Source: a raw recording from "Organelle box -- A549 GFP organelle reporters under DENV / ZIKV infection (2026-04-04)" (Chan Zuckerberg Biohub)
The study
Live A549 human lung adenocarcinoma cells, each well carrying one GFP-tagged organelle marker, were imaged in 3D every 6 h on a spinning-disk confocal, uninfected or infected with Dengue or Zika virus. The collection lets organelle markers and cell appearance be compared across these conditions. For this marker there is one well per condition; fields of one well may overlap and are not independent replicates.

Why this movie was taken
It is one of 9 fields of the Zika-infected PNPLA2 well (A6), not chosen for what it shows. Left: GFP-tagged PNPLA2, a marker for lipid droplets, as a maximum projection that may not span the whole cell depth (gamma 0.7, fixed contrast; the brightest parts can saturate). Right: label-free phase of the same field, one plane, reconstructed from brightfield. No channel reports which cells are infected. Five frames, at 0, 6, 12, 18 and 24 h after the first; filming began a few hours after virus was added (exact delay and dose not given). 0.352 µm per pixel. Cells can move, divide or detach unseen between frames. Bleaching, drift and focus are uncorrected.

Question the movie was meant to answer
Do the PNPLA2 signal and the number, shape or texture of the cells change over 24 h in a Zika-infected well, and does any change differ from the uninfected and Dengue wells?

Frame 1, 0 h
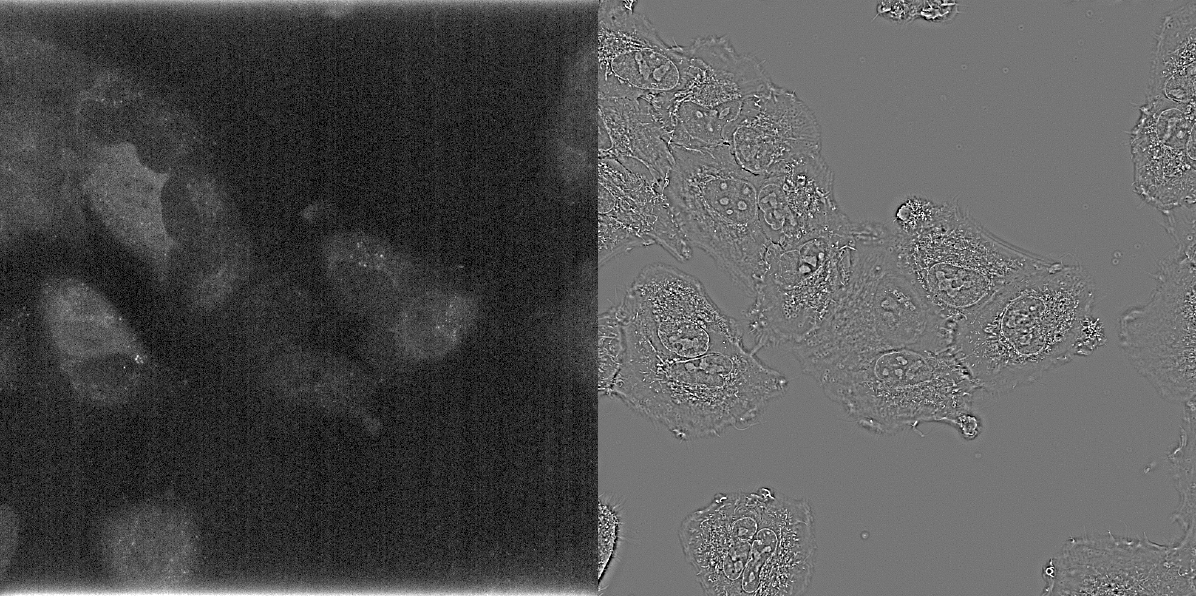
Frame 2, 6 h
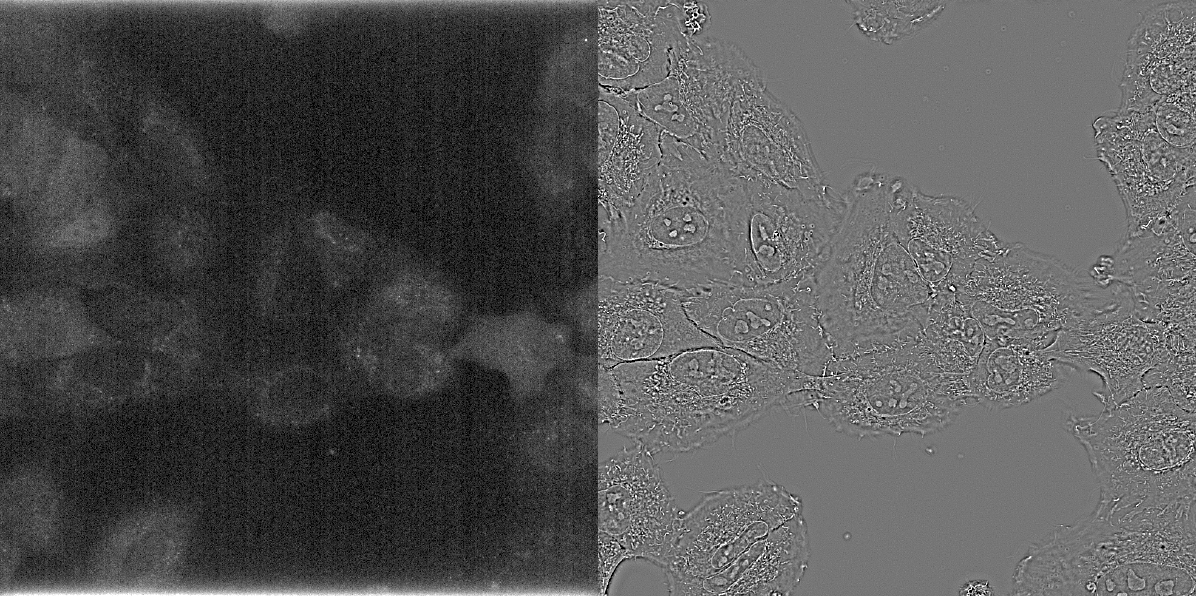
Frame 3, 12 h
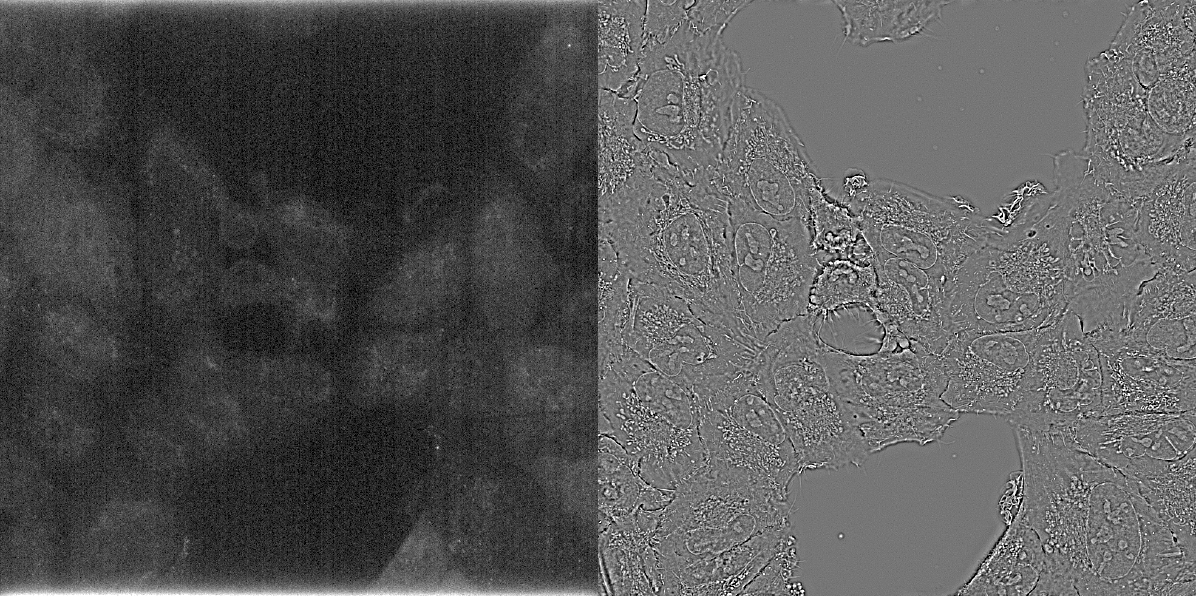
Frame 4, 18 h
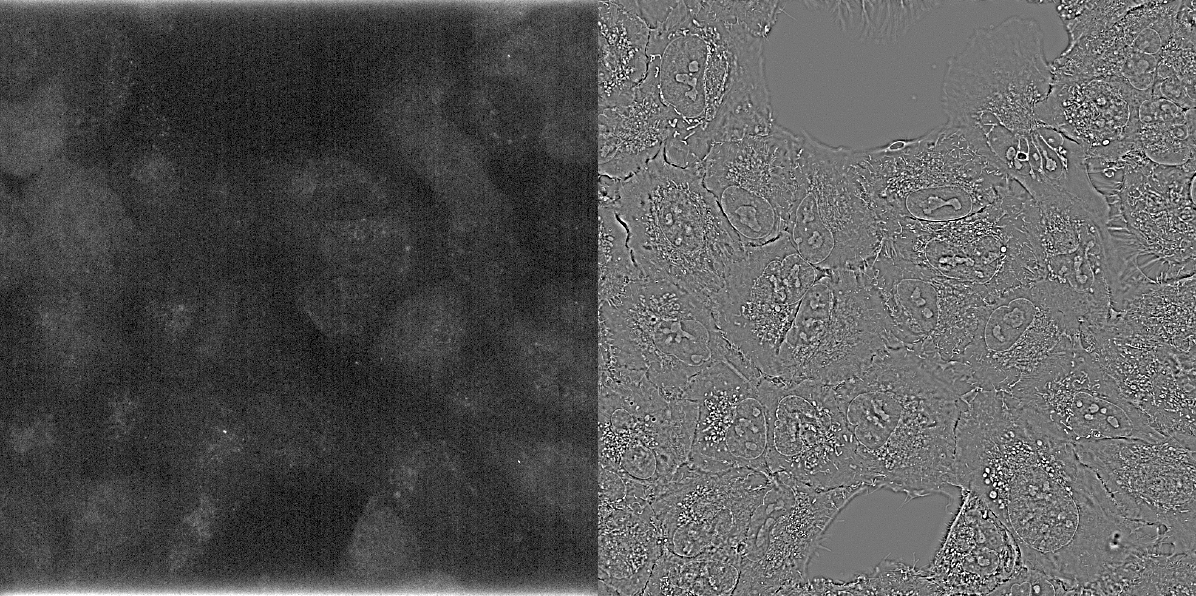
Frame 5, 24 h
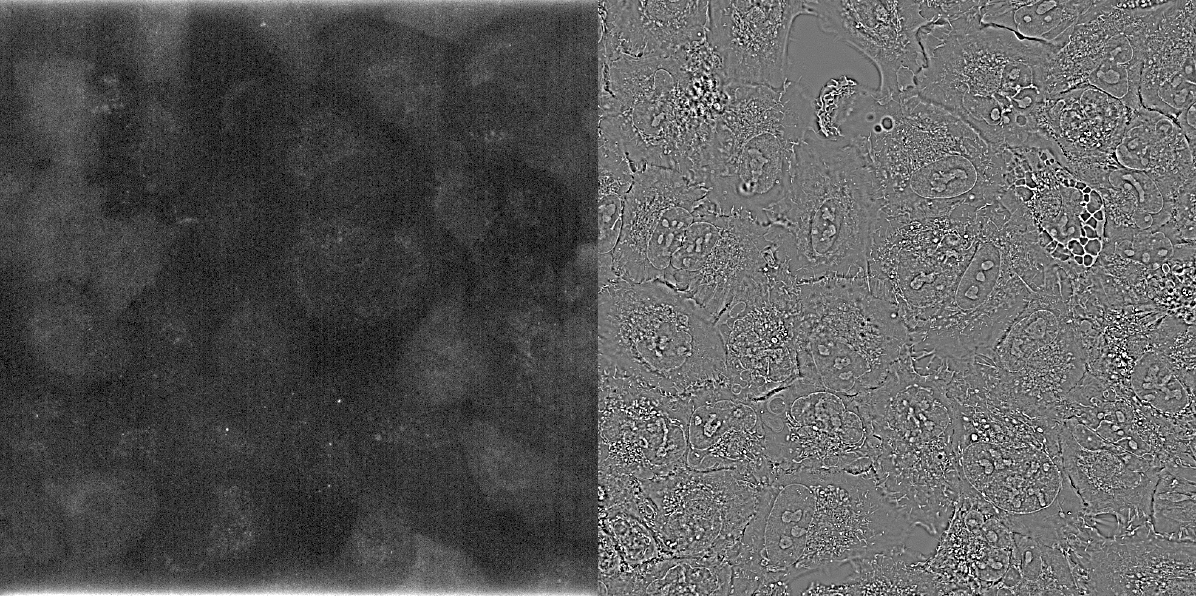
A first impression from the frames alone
One cell packs its cytoplasm with large vacuoles that carry no PNPLA2, probably within 6 h, while its neighbours stay flat. Seen: at 24 h close-packed, polygon-bordered vacuoles crowd around one nucleus. PNPLA2 does not outline them, and the probable same cell had none at 18 h. Established: Zika drives ER vacuolation and paraptosis-like death in other human cells. Inference: the missing lipase rim argues against giant lipase-coated droplets and favours swollen ER or endosomes. Droplets that exclude ATGL because other coat proteins occupy them remain possible. The all-or-none contrast with neighbours could reflect uneven infection or a threshold in one stressed cell.

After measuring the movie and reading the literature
A few Zika-well cells fill with watery bubbles
In three filmed areas of one Zika-infected dish of lung cells, three cells became packed with large, probably watery bubbles by the last time point, resembling a known Zika effect in other human cells, but nothing here shows that these cells were infected or what the bubbles are made from.

First, what could not be tested: whether the vacuolated cell is infected, whether the vacuoles are ER, whether the cell dies, and whether this repeats in another well. No marker, later frame or replicate well exists. The rim test in the main cell was run and is inconclusive.

Seen: in the main movie one cell, at 24 h only, is crowded with polygon-walled compartments 2.2-6.1 µm across (12 measured). No such cell is in the field at 0-18 h. Its 18 h precursor is probable, not proven. At least one other cell has coarse dark granules, so neighbours are not uniformly flat.

Seen: across three Zika fields of one well there are three foam or ballooned cells, one per field, and two more with perinuclear pockets. In two uninfected fields and one Dengue field there are none with foam, but one Dengue cell has pockets. This is unblinded inspection. My automatic counters did not isolate vacuoles, and one did not separate Zika (70-120) from Dengue (75). Three fields against three is p = 0.1 even if they were independent, which they are not.

What fills them? Lumens are phase-dark in all three fields, and one clear PNPLA2 droplet is phase-bright. GFP puncta average 7-10 grey levels brighter in phase than their local ring in six movies, but only 56-67% are individually brighter, so this supports watery contents without proving them. In the two brighter fields 25 of 25 lumens exclude GFP, in 4 of 4 cells beyond random placement, with no excess in the walls. In the main cell it is 9 of 12, and a weak rim is not excluded (+1.8 against a limit of 2.2). The foam is in a single phase plane, so projection did not make it; the GFP projection could hide a thin rim.

Inferred: Zika-associated ER swelling (about 55%), because it matches a reported effect. Swollen endosomes or lysosomes (22%) and a well or stress effect (14%) remain open; giant droplets are unlikely (4%). Paraptosis is untested.

The record reports no phenotype and has no paper. The nearest paper opened is PMC6971992, a review of ER-derived vacuoles in Zika-infected cells; myoblasts and neural progenitors are also reported. Four A549 Zika papers had no vacuole description in word searches. What may be new is only a live A549 example. ER-lumen, LAMP1 and viral antigen labels, scored blind in replicate wells, would settle it.

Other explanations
1. Swollen endosomes, lysosomes or macropinosomes (about 22%). For: large, GFP-free, thin-walled lumens. Against: nothing in these images; needs LAMP1 and ER markers.
2. Stress, crowding or a well effect unrelated to virus (about 14%). For: one well per condition; a Dengue cell with pockets. Against: no foam cell in two crowded uninfected fields, though these sample few cells.
3. Fluid pockets beside a retracted or engulfed cell (about 4% for the main cell, clearly more for two ZIKV_3 cells and the DENV_1 cell). For: crescent pockets around a compact body. Against for the main cell: many polygonal compartments in one outline.
4. Giant lipid droplets without PNPLA2 (about 4%). For: a minority (33-44%) of GFP puncta are not phase-bright locally, and a weak rim is not excluded in the main cell. Against: large lumens are strongly phase-dark, while the one clear droplet is phase-bright and puncta average 7-10 grey levels brighter than their local ring in all six movies.
5. Imaging artefact (about 1%). Phase is one plane, so projection cannot make the foam; reconstruction filtering exaggerates edges and defocus can reverse polarity, but neighbours in the same plane are in focus and foam is confined to single cells. The GFP maximum projection could hide a weak rim or fill a lumen with cytoplasm from above and below; it cannot create the dark lumens.

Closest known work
Nearest opened: PMC6971992, a review stating that time-lapse and electron microscopy showed extensive ER-derived vacuoles and paraptosis-like death in Zika-infected cells. Same: massive vacuolation. Differs: infection and ER origin were shown there, not here. What is left as new: at most a live A549 example with a droplet-lipase marker.
PMC7508361 (opened): vacuolation in Zika-infected myoblasts, 48 h electron microscopy; says most cell lines show this effect.
PMC9555206 (opened): vacuoles in Zika-infected neural progenitors; names HeLa, fibroblasts and astrocytes as the earlier cases.
PMC7697661 (opened): vacuoles, called autophagic in one passage, in neural progenitors.
PMC7381349 (opened): Zika lowers droplet number in Huh-7; differs, no large vacuoles in passages read.
PMC13288479, PMC7349056, PMC5850379 (opened): Zika in A549, no match for "vacuol". PMC7290589 (opened): matches only in a reference. Word searches do not cover their figures.
PMC5470047 (Monel 2017): the original report; attempted, could not be opened, known here only through citing papers.

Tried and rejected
Three automatic vacuole counters failed. The closed-wall detector missed most visible vacuoles, so its zeros are not used. The watershed counter (contrast above 45) gave 70, 113, 120 regions at 24 h in Zika fields, 29 and 36 uninfected, but 75 in Dengue: this does not separate Zika from Dengue, and it marks borders, granules and debris. The stricter version gave 17, 19, 19 against 3, 9 (uninfected) and 13 (Dengue), and its cluster count did not find the foam cells reliably (at 24 h 0, 2, 0 in Zika fields). An ROI comparison of GFP by watershed regions gave the ZIKV_3 ballooned cell a wall (79) brighter than the rest of its box (72); that box includes the bright band at the top edge and pixels outside the cell, and the seeded local test did not reproduce it (-4.6). Cross-correlation found no convincing field overlap and no reliable drift. Rejected: that a missing rim alone excludes lipid, and that GFP puncta are uniformly phase-bright.

